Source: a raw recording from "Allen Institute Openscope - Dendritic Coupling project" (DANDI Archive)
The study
The collection was made to ask whether coupling between apical dendrites and cell bodies of cortical pyramidal neurons depends on how well visual input matches predictions. Mice were habituated to Gabor-patch sequences and natural movies, whose patterns were violated in later sessions.

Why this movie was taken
It samples a session with regular sequences and no violations. Awake head-fixed male mouse 660986 (Rbp4-Cre;Camk2a-tTA;Ai93, 77 days), free to run on a wheel; anteromedial visual area. Layer 5 pyramidal neurons express GCaMP6f (brighter when calcium rises with activity). Two simultaneous two-photon planes: left, nominal 27 µm, aimed at apical dendrites; right, nominal 369 µm, aimed at cell bodies. Bright cells can ghost at the same spot in the other panel. Blank screen 0 to 9.8 s, then Gabor sequences to 42.5 s (four 0.3 s images, 0.3 s blank, every 1.5 s). Running speed is about 0 until roughly 10.6 s, 1 to 9 cm/s until about 34 s, then 0. Recorded at 11.2 Hz, 3 raw frames averaged per movie frame (about 0.27 s), so single images are barely resolved. Motion-corrected and denoised by the authors; contrast fixed separately per panel, gamma 0.7; scale not recorded; orientation may be rotated or mirrored.

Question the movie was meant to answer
Does fluorescence in either plane change over the clip, where and when, and is any change related to the visual stimulus, to running, or to activity in the other plane?

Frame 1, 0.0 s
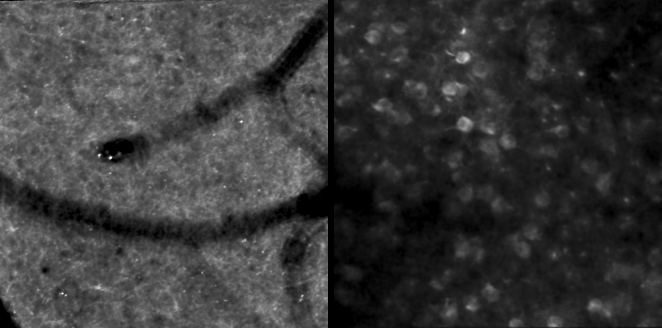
These are layer 5 pyramidal neurons in anteromedial visual cortex, sampled at two levels. Each sends an apical dendrite toward the pia, where its tuft receives largely long-range and feedback input, while the basal dendrites and soma lie deep. In other work, somatic spikes can back-propagate into the apical tree and tuft calcium spikes can promote somatic bursts, so the recording asks how tightly the two ends rise and fall together, here during predictable visual input. GCaMP6f reports calcium, a delayed, smoothed proxy for firing or dendritic spikes.

In the superficial plane, fine processes form a dense felt of neuropil with scattered bright puncta, probably dendrite segments in cross-section. Unlabelled blood vessels cross it as dark branches, and the branch that ends in a dark pit may dive into the cortex. In the deep plane, dozens of somata appear, many as rings because the indicator is largely kept out of the nucleus. Three neighbours are brightest, some with short processes attached; they may be active or simply express more indicator, which one frame cannot separate.

The mouse is still, before a blank screen, so this is the spontaneous baseline. Dendrites cannot be assigned to particular somata from these two planes.

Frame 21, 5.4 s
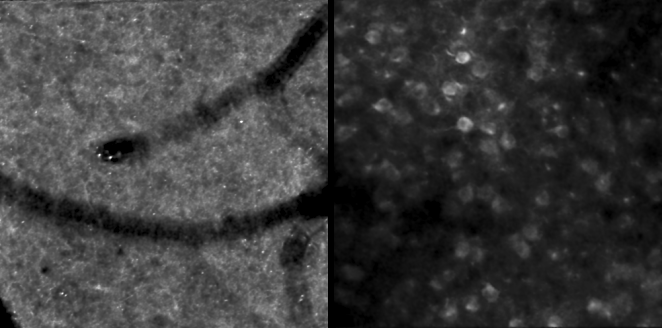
Individual layer 5 neurons are firing spontaneously in brief, sparse events, with the screen blank and the mouse still, so neither Gabors nor running are needed. At 1.9 s, thin dendritic branches light up beside the vessel fork and below the large vessel, with no matching flash among the somata. Their cell body may lie outside the deep plane, or the event may be confined to dendrites.

By 2.7 s those branches have faded and a different set has lit up, from the dark pit to the large vessel and below it, while one deep soma flares. Both first rise together, faintly, at 2.4 s. The soma lies beneath the spread of these branches, so this is probably one neuron's tuft and body active together, by back-propagating spikes, a tuft calcium spike or both; the order is unresolved. The round superficial spot matching the soma's position is likely its ghost, but the elongated branches are not.

The branches nearly vanish by 3.5 s, while the soma dims over about two seconds. A soma brightens modestly at 4.5 s, and at 4.8 s a compact deep cell beyond the bright neighbours flares sharply, with only short, scattered superficial pieces and its own ghost. It fades by 5.4 s, probably a short burst. The three bright neighbours stay steady, favouring high indicator or resting calcium.

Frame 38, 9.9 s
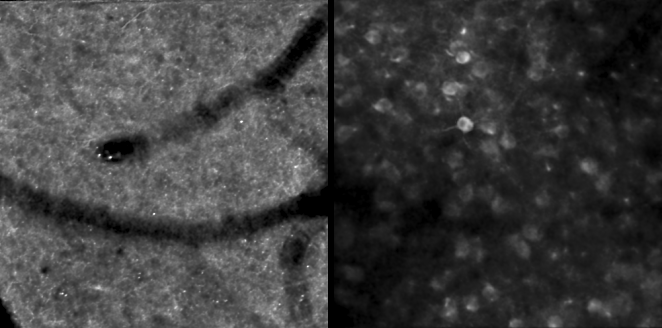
Sparse, asynchronous firing continues through the rest of the blank period, with different layer 5 neurons taking turns rather than the population rising together. At 6.2 s one deep soma flares and is back near baseline by 7.0 s, as expected from a short burst or a few spikes reported by GCaMP6f. No broad branch set lights up with it, so tuft and soma need not visibly rise together, though its tuft may lie outside the thin superficial plane. At 8.3 s a small patch beside the uppermost bright neighbour flashes and fades, probably a dendrite or the edge of another cell.

At 9.4 s a scattered set of superficial dendrites lights up between the edge, the large vessel and the region below it, just as a small rod-shaped element beside a soma near the deep plane's lower edge flares. Both fade over the next half second. They could be two levels of one neuron, although a single coincidence cannot show it. By 9.9 s another soma, which had also brightened slightly at 6.2 s, is brighter again.

The Gabors have only just begun, leaving little time for visual spiking and calcium to build, so a visual cause for this last rise is possible but unproven; running has not yet registered.

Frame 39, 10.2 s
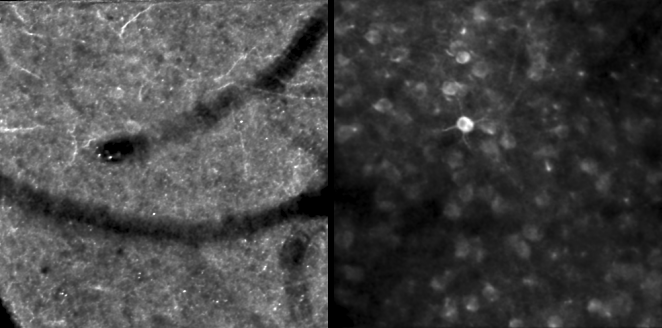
One layer 5 neuron now fires strongly: the lowest of the three bright neighbours flares, and several of its basal or proximal dendrites fill with calcium signal. So it is active as well as bright at rest. Within the same 0.3 s, dendritic branches light up across much of the superficial plane, from its edge to the dark pit and along and beyond the vessel fork. They spread around the soma's position, as a broad tuft would, so this is probably whole-cell activation, through back-propagating spikes, a tuft calcium spike or both. Other tufts may contribute. The faint ring above the pit is probably the soma's ghost; the branches are not.

The neuron does not act alone. About 15 of some 156 cell-like spots in the deep plane rise above their resting level, against two to seven in the preceding half second, and the neuropil of both planes brightens by about 4%. Most somata still stay unchanged, so this looks like a modest, wider rise with one dominant burst.

The first Gabors began 0.4 s earlier. Running is about to register, and its speed is known only as 2.1 s averages, so the first image, an arousal change that accompanies running onset, or both could drive the rise.

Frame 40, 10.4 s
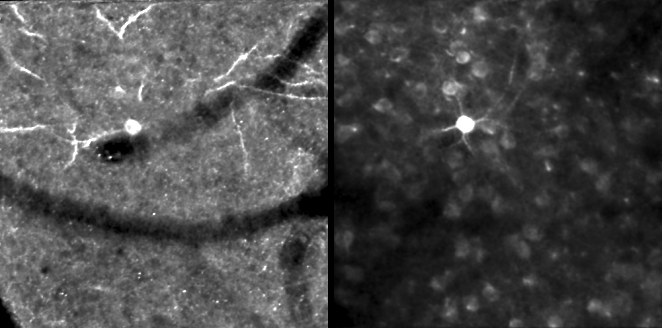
The same layer 5 neuron keeps driving calcium up through both levels, probably because a burst is continuing or GCaMP6f is still catching up with one. Its soma now saturates the display, and its basal dendrites brighten farther from the cell body. The branches that lit at 10.2 s intensify together from the superficial plane's edge to the vessel fork, with no visible spread from one end. Near-simultaneous recruitment of so many branches strengthens the case for one broad tuft active with its soma. Back-propagating spikes and tuft calcium spikes remain indistinguishable at this frame rate. A deep structure at the far edge flares in the same frame, so some branches at the fork could be its tuft instead.

The bright disc above the pit matches the soma's position and is its ghost; the dendrite stretch leading to it may partly be a ghost of a basal dendrite, but the distant branches cannot be.

The wider rise also continues: more than 20 of about 156 cell-like spots are now above their resting level, and neuropil brightens further in every part of both planes. The burst therefore rides on a partly shared change in network state, although most somata stay unchanged. Movement-preparatory arousal and the first Gabors remain the obvious candidates.

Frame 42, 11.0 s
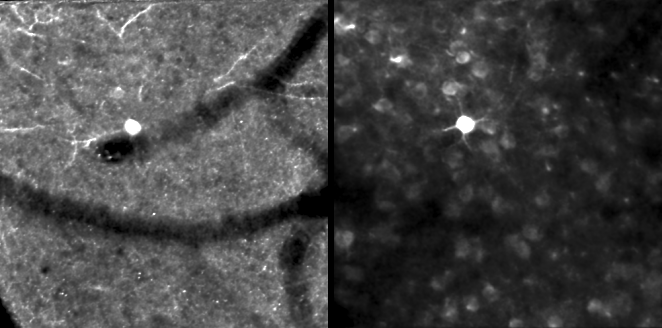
The burst-driven calcium signal now separates by compartment: this layer 5 neuron's tuft is fading while its soma stays loaded. The branches still hold at 10.7 s, then dim together by 11.0 s, as do the farther basal dendrites, whereas the saturated soma's ghost becomes a fuller, brighter disc, suggesting somatic calcium is still rising. Thin dendrites have more membrane per volume and usually clear calcium faster, so this need not mean the two ends have uncoupled. But vessel edges and fine deep structures also change at 11.0 s, just after running starts, so a small depth shift may have taken some branches out of focus.

At 11.0 s two other deep cells or processes flare toward the edge nearest the superficial plane's corner branches, where another small set of dendrites lights up. These may be partners, but the match is unproven. Running onset, the first Gabor sequence or chance could explain them; most somata remain unchanged.

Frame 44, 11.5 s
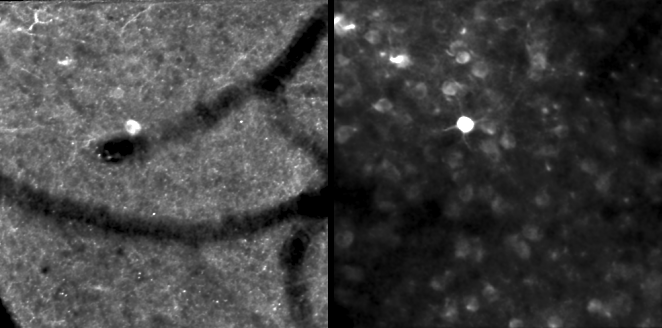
The large burst is ending: this layer 5 neuron's tuft clears most of its calcium within half a second, while its soma, still saturated, lags. Branches from the edge to the vessel fork fade together, and the basal dendrites dim. The soma's ghost turns from a full disc into a dimmer ring, so somatic calcium is probably now falling too. The vessels keep darkening until about 11.2 s, so a small depth shift may have helped the branches disappear; dimming of the basal dendrites in the other plane favours clearance as the main cause.

A separate event outlasts it. Near the corner, the two deep cells or processes stay bright, one spreading into a larger patch, while a forked superficial dendrite peaks at 11.2 s and persists. These branches therefore probably belong to another neuron, perhaps one of those two. The short superficial patch below them matches the larger deep flare's position and is probably its ghost.

Some 15 to 20 other deep spots remain raised, so the network rise has not ended with the burst. Running and the Gabors now overlap, so neither can be singled out as the cause.

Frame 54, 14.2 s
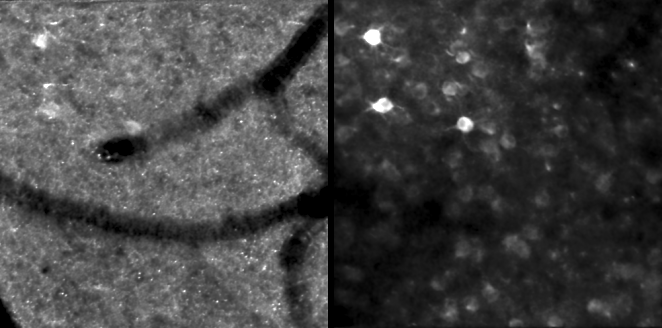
Activity passes to other layer 5 neurons while the first burst neuron clears its calcium. Its soma's dark nucleus re-emerges by 12.8 s as saturation lifts, yet it stays bright at 14.2 s, long after its tuft faded. The corner's forked dendrite vanishes by 12.0 s, and the two deep flares fade over the next second, again with the thin branches clearing first.

Between 11.8 and 12.8 s several dendrites light up in turn toward the opposite lower corner of the superficial plane, strongest around 12.3 to 12.6 s. One soma at the deep plane's far edge flares at 12.0 s, and several scattered ones at about 12.6 s, one of them beneath these branches; no pairing is proven. Between 13.6 and 14.2 s, two previously dim somata flare almost together, one filling its proximal dendrites, so both probably fired bursts. Two superficial blobs match their positions and are probably ghosts; the short dendrite between these and the fine branches near the top edge are more likely real. Unlike the first burst, neither flare brings an obvious broad tuft, so somatic bursts need not visibly engage this plane.

Running and Gabors both continue; the joint flare could reflect either, shared input or chance.

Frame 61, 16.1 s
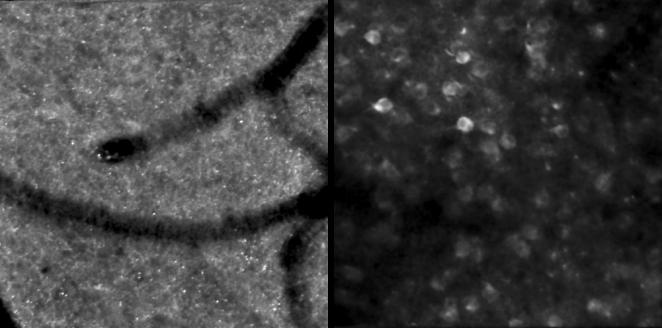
The two jointly flaring layer 5 neurons now part company, so they were not held in a shared rhythm. The upper soma loses most of its excess calcium by 15.5 s, while the lower dims by 15.0 s, rises modestly again at 15.5 to 15.8 s, then falls, probably because it fired a few more spikes. Their superficial blobs fade alongside them, and the lower one's returns faintly, supporting the ghost reading.

Activity otherwise keeps changing hands. A compact deep spot, perhaps a small soma or a dendrite in cross-section, peaks at 14.7 to 15.0 s, as a ring-shaped soma near the upper edge rises and fades. Another soma rises near that edge at 16.1 s. In the superficial plane, thin dendrites above and beside the pit appear at 15.0 s and are gone by 15.5 s, without an identifiable somatic partner.

This sparse turnover during Gabors and running shows no common population rise, though brief stimulus-locked responses could be missed.

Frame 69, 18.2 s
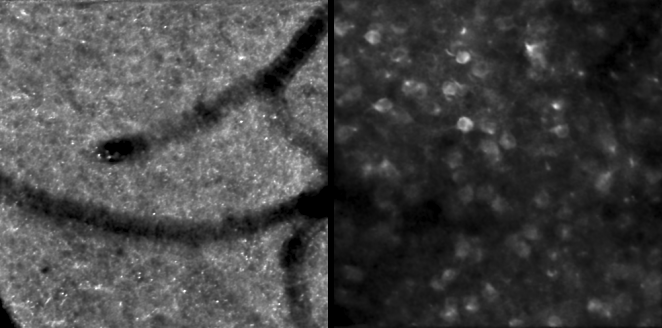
After a quiet stretch in which leftover calcium mostly clears, layer 5 activity picks up across both levels, with more cells overlapping than in the preceding seconds. The soma near the upper edge fades by 16.3 s, and a bright soma with a short process dims gradually to 17.4 s. At 16.9 s a deep process and a distant superficial spot flash and fade.

At 17.9 s an irregular deep cell below that process flares sharply, probably a short burst, while dendrites light up at the superficial plane's lower corner, side and upper edge. They lie far from the flaring cell and match no ghost position, so their owner is unknown. By 18.2 s that cell is dimming, but several scattered somata and fine processes brighten together modestly.

This could be shared drive from the Gabor sequence, running-related arousal or chance. Most somata remain unchanged, and slight vessel changes at 18.2 s mean a small depth shift may contribute.

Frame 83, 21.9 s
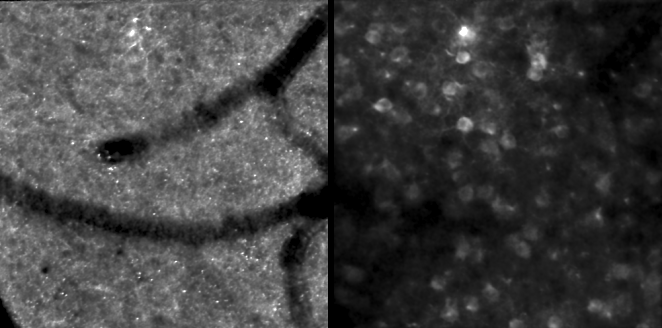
A second layer 5 neuron now fires a strong burst that engages both ends of the cell. Between 20.6 and 21.4 s, a soma just above the uppermost bright neighbour saturates, and thin basal dendrites fill with calcium far around it. Directly over it, several thick, diverging superficial branches light up. The blob at the soma's position is probably a ghost, but the branches differ in shape from the deep dendrites, so they are probably its own apical tuft. By 21.9 s the tuft and basal dendrites keep only a fifth to a third of their peak signal while the soma keeps most of its own, the same compartmental order as the first burst.

Earlier, the modest joint brightening at 18.2 s faded by 19.5 s. At 19.8 s dendrites arc above and beside the pit for about half a second as several deep somata flare, with no provable owner. At 18.5 s and again at 20.1 s, fine branches at the vessel fork light up exactly when a structure at the deep plane's far edge flares. The same pair rose together within the 10.4 s event, so they are probably two levels of one neuron.

Two abutting somata near the irregular cell then brighten in turn. Running and Gabors continue, and most somata stay unchanged, so the big burst is cell-specific.

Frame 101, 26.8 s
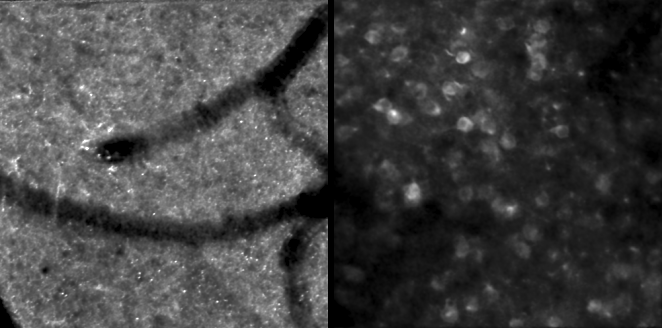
Activity passes quickly through several layer 5 neurons, with a lull before the dendrites engage again. By 22.7 s the previous burst neuron has lost most of its somatic signal. The lowest soma of a stacked cluster then flares, and the uppermost follows at 23.5 s with short dendrites filled. A blob in the superficial plane moves from one soma's position to the other's, so it is probably their ghost.

Near the lower edge a soma flares at 23.5 s without superficial branches, and again at 24.4 s. At 24.1 to 24.4 s the scattered branch set first seen at 9.4 s lights up again, together with the same rod-shaped element beside that soma. The repeat suggests that the branches and rod belong to one neuron, probably not the larger soma. Nearly all of this clears by 25.2 s, while Gabors and running continue.

At 26.0 s a diagonal dendrite beside the pit brightens without an obvious somatic flare and fades at once. At 26.8 s a different set, short forked branches around the pit and one crossing the large vessel, lights up as two somata beneath them and one farther away brighten. Either nearby neuron, or both, could own this second set; the earlier dendrite is not its onset.

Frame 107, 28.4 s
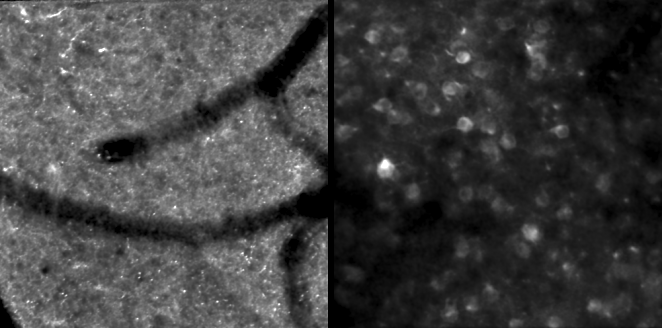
Layer 5 activity keeps passing from cell to cell, and the dendrites around the pit now follow one soma closely. The branches around the pit and across the large vessel dim by 27.3 s and partly light up again at 27.6 s. The lower of the two somata beneath them dips and rises again over the same frames, while the soma above simply fades. So the lower cell is the likelier owner, probably firing two short bursts, and its branches again clear before its body.

At 27.3 s two widely separated somata flare together and decay over half a second, probably brief bursts; the faint superficial discs at their positions are likely ghosts, and neither brings a broad tuft.

Near the superficial plane's corner, small branches brighten at 28.1 s. By 28.4 s they are joined by more between that edge and the pit, just as a modestly raised soma saturates. The branches lie far to one side of that soma, so partnership is possible but unproven. Another deep soma also rises from 28.1 s. Most somata stay unchanged during continuing Gabors and running, so the flares are not one synchronous population event.

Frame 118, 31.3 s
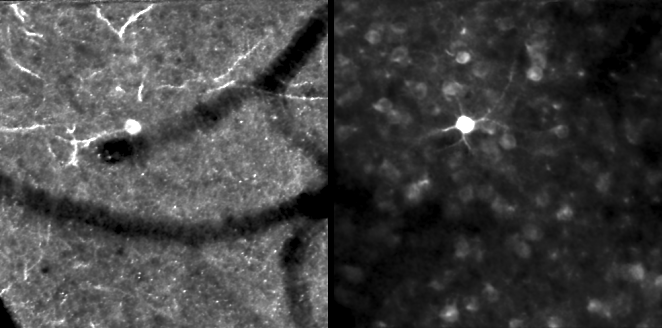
The layer 5 neuron that burst at 10.2 s fires strongly again, and the return of its pattern greatly strengthens the link between its two levels. By 31.3 s its soma saturates and its basal dendrites fill, while superficial branches light up from the plane's edge to the vessel fork, closely resembling the first event. Two separate tufts joining it by chance both times is unlikely, so most are probably its own. The disc above the pit, and perhaps part of the adjoining stretch, is ghost. The first burst fell at the edge of running and this one well inside it; long silence through intervening Gabor sequences argues against reliable visual locking.

Earlier, the corner branches are largely gone by 28.9 s. At 29.4 to 29.7 s the larger soma near the lower edge, which flared at 23.5 and 24.4 s, flares longest, now with long branches beside its position that clear by 30.2 s while it stays bright. Those branches were dark during its earlier flares, so if they are its tuft, stronger firing was needed to recruit it. At 30.5 to 30.8 s branches around the vessel fork and below flash as a cell at the deep plane's edge rises and falls in step, a plausible partner.

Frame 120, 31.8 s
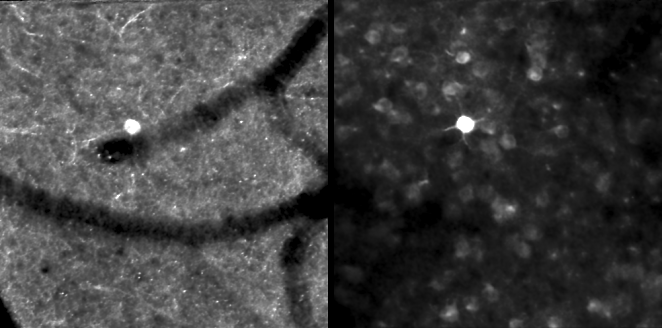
The layer 5 neuron's second burst follows the same compartmental course as its first: the tuft clears calcium quickly while the soma stays loaded. Its superficial branches, from the edge to the vessel fork, hold with slight dimming at 31.6 s, then fall together to under a third of their peak by 31.8 s, as the farther basal dendrites also dim. The soma stays saturated and its ghost remains a nearly uniform disc, brightest at 31.6 s and scarcely dimmer at 31.8 s, so somatic calcium is still close to its peak. The vessel outlines hold steady, so rapid clearance from thin dendrites explains the fading better than a depth shift. Such a repeatable lag reflects compartment size and indicator kinetics at least partly, and does not show uncoupling.

As this tuft fades, fine dendrites light up below the pit, and a soma cluster beside the large vessel brightens at 31.8 s. They lie fairly near each other, but partnership is unproven. Two other somata lose their excess signal, so turnover continues during running and Gabors.

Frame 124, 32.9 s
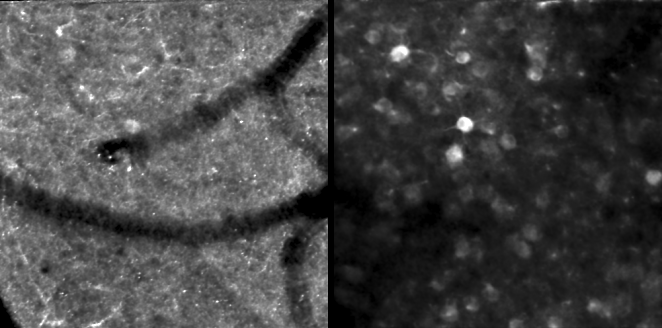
Several layer 5 neurons become active nearly together, in one of the more coordinated moments so far, while the twice-bursting neuron clears its calcium. Its ghost disc dims steadily from 32.1 s and its nucleus re-emerges by 32.6 s. The dendrites below the pit and the soma cluster beside the large vessel fade by about 32.4 s.

At 32.6 s, two somata begin to rise, one with a long curved process and the other just below the burst neuron. By 32.9 s both flare, as does a third at the deep plane's far edge; the number of raised cells roughly doubles from 32.1 s. In the superficial plane, scattered branches light up around the first soma's position, toward the vessel fork and, as a forked dendrite, near the lower corner. The disc there and the glow inside the pit match two of the somata and are probably ghosts. The branches may belong to several tufts, but cannot be assigned.

Shared input, perhaps from the Gabors or running state, is plausible, but one joint rise could be chance, and most somata remain unchanged.

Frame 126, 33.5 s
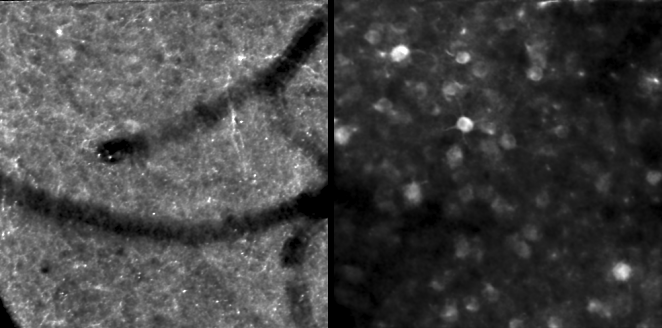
The near-joint rise breaks up and activity passes to a new set of layer 5 neurons, so the coordination at 32.9 s was brief. The scattered superficial branches fall by about a third by 33.2 s and two thirds by 33.5 s. The soma below the twice-bursting neuron fades fast and the far-edge soma more gradually, while the one with the curved process stays bright.

By 33.2 s the soma above the dark lower region has flared again, and the same short forked branches around the pit and across the large vessel light up with it, as at 26.8 and 27.6 s. This return makes it probable that they are that neuron's tuft. Another soma rises at the deep plane's near edge, and one toward the far lower corner flares by 33.5 s, probably a short burst.

Thin branches on both sides of the large branching vessel and around its fork start to rise at 33.2 s and peak at 33.5 s, exactly as the far-edge structure flares. The fork branches rose with that structure at 10.4, 18.5 and 20.1 s too, so they are probably two levels of one neuron; the long branch below the vessel also took part at 10.4 s. Gabors and running continue, so neither singles itself out as the cause.

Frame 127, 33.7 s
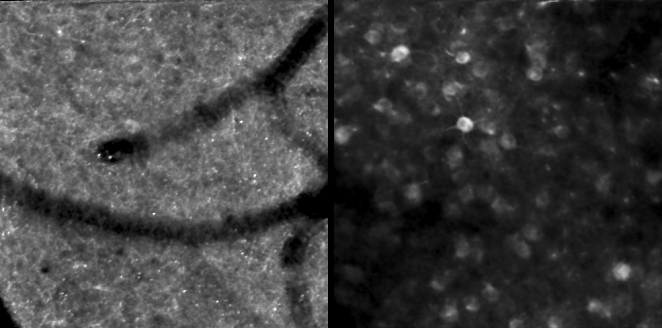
The branch set around the vessel fork is already clearing its calcium, so this was a brief dendritic event, probably from a few back-propagating spikes or one short tuft spike rather than a sustained burst. Within one 0.3 s step the branches on both sides of the large vessel and the long one below it fall to about 40% of their peak, a pace similar to the twice-bursting neuron's tuft. Vessel outlines and steady somata hold, so a depth shift is an unlikely cause.

The deep structure at the far edge dims at the same time but keeps nearly 60% of its peak, as expected if it is a thicker part of the same neuron. Several somata also lose signal, including those near the far lower corner, above the dark lower region and at both edges, but the corner cell stays clearly bright: again, the bodies lag behind thin branches.

Few new cells take over, although many stay raised from their earlier flares. The Gabors continue and the mouse is only about to stop, so this pause cannot be pinned on either.

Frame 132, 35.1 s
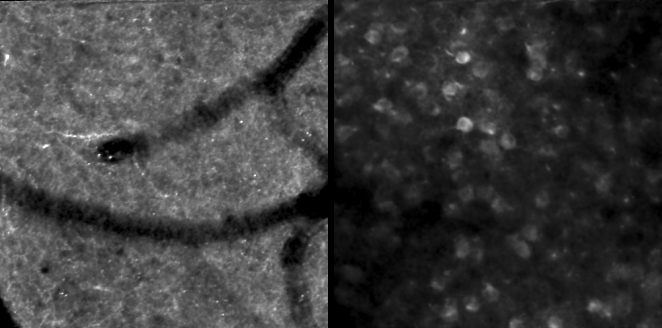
Dendrites around the pit now activate in sequence rather than all at once, unlike the near-simultaneous tuft events of the twice-bursting neuron. A diagonal branch beside the pit and an arc above it begin to light up at 34.3 s and peak at 34.5 s. The soma next to the twice-bursting neuron flares over the same period. Yet the same diagonal branch lit up at 26.0 s while that soma stayed flat, so the match here may be chance and the owner may lie outside the deep plane.

As the diagonal branch fades, the branch along the pit's upper side brightens toward the plane's edge and is strongest at 35.1 s, joined by a fine branch below the pit. This later wave has no matching somatic flare and did not occur at 26.0 s, so it probably reflects another tuft or branch-specific dendritic spikes. In primary visual cortex, tuft events confined to one branch were about 3% of the total (PMC6974354), which favours another tuft. The forked dendrite at the lower corner, lit at 32.9 s, also flashes again at 34.3 s.

Meanwhile the deep plane quietens as running ends: raised cells fall from about 17 at 33.7 s to 6 at 35.1 s although the Gabors continue. Loss of running-related drive is the simplest explanation, though a small depth shift may contribute.

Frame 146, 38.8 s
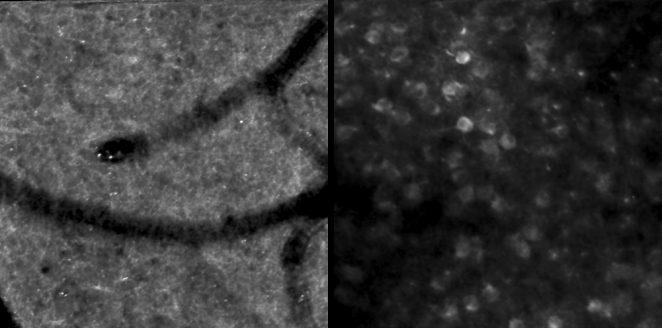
Layer 5 activity falls to one of its quietest stretches so far, yet one neuron still engages both levels. The late dendritic wave beside the pit is back near neuropil level by 35.6 s, and the raised somata dim. The three bright neighbours persist, again favouring high indicator or resting calcium over repeated bursting. At 36.1 s the forked dendrite at the lower corner, lit at 32.9 and 34.3 s, flashes again without a somatic partner, so its cell body probably lies outside the deep plane.

At 37.7 to 38.0 s the soma above the dark lower region flares, and the short forked branches around the pit and across the large vessel light up with it, as at 26.8, 27.6 and 33.2 s. They are probably its tuft. The mouse is now still, so running is not needed for this pair to rise together. At 38.0 s the fork branches and the far-edge structure also flare together again. By 38.8 s both events are over, and only short dendrites below the large vessel remain lit, owner unknown.

About two of 156 cell-like spots are raised at a time, against 13 during running, although the Gabors continue. Their presence alone therefore does not sustain activity, and reduced drive after running is the likelier explanation.

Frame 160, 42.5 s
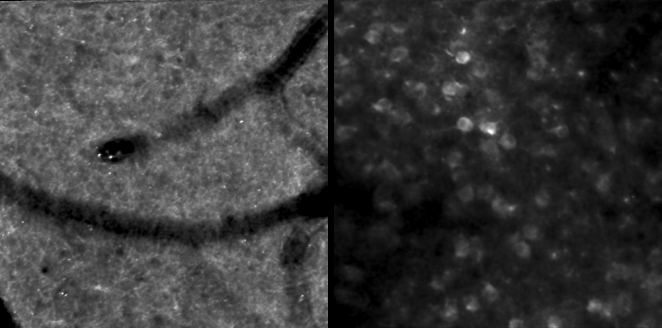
Layer 5 activity stays sparse to the end, with isolated cells firing briefly while the mouse is still and the last Gabors play. A deep process near the far edge brightens at 39.3 s. At 39.6 s dendrites beside the pit light up as a deep cell close beneath them flares, a possible pair seen only once. At 41.2 s a ring-shaped soma near the upper edge flares and is nearly back to baseline by 42.0 s, probably after a few spikes, without a visible tuft. At 41.5 s the fork branches and the far-edge structure rise together once more.

From 42.3 s the soma beside the twice-bursting neuron flares sharply and a smaller structure below it brightens, while the twice-bursting neuron stays unchanged, so the activity is cell-specific. The small superficial spot near the flaring soma's position is probably its ghost; no branch set joins it.

Across the clip, both planes change through brief, cell-specific events, with and without Gabors or running. Several branch sets return with the same deep cell, in running and in stillness, which is the best evidence for coupling; many somatic flares lack a visible tuft partner. Activity is several times denser during running than in either still period, with or without Gabors. No reliable visual locking appears, though one clip tests it weakly.

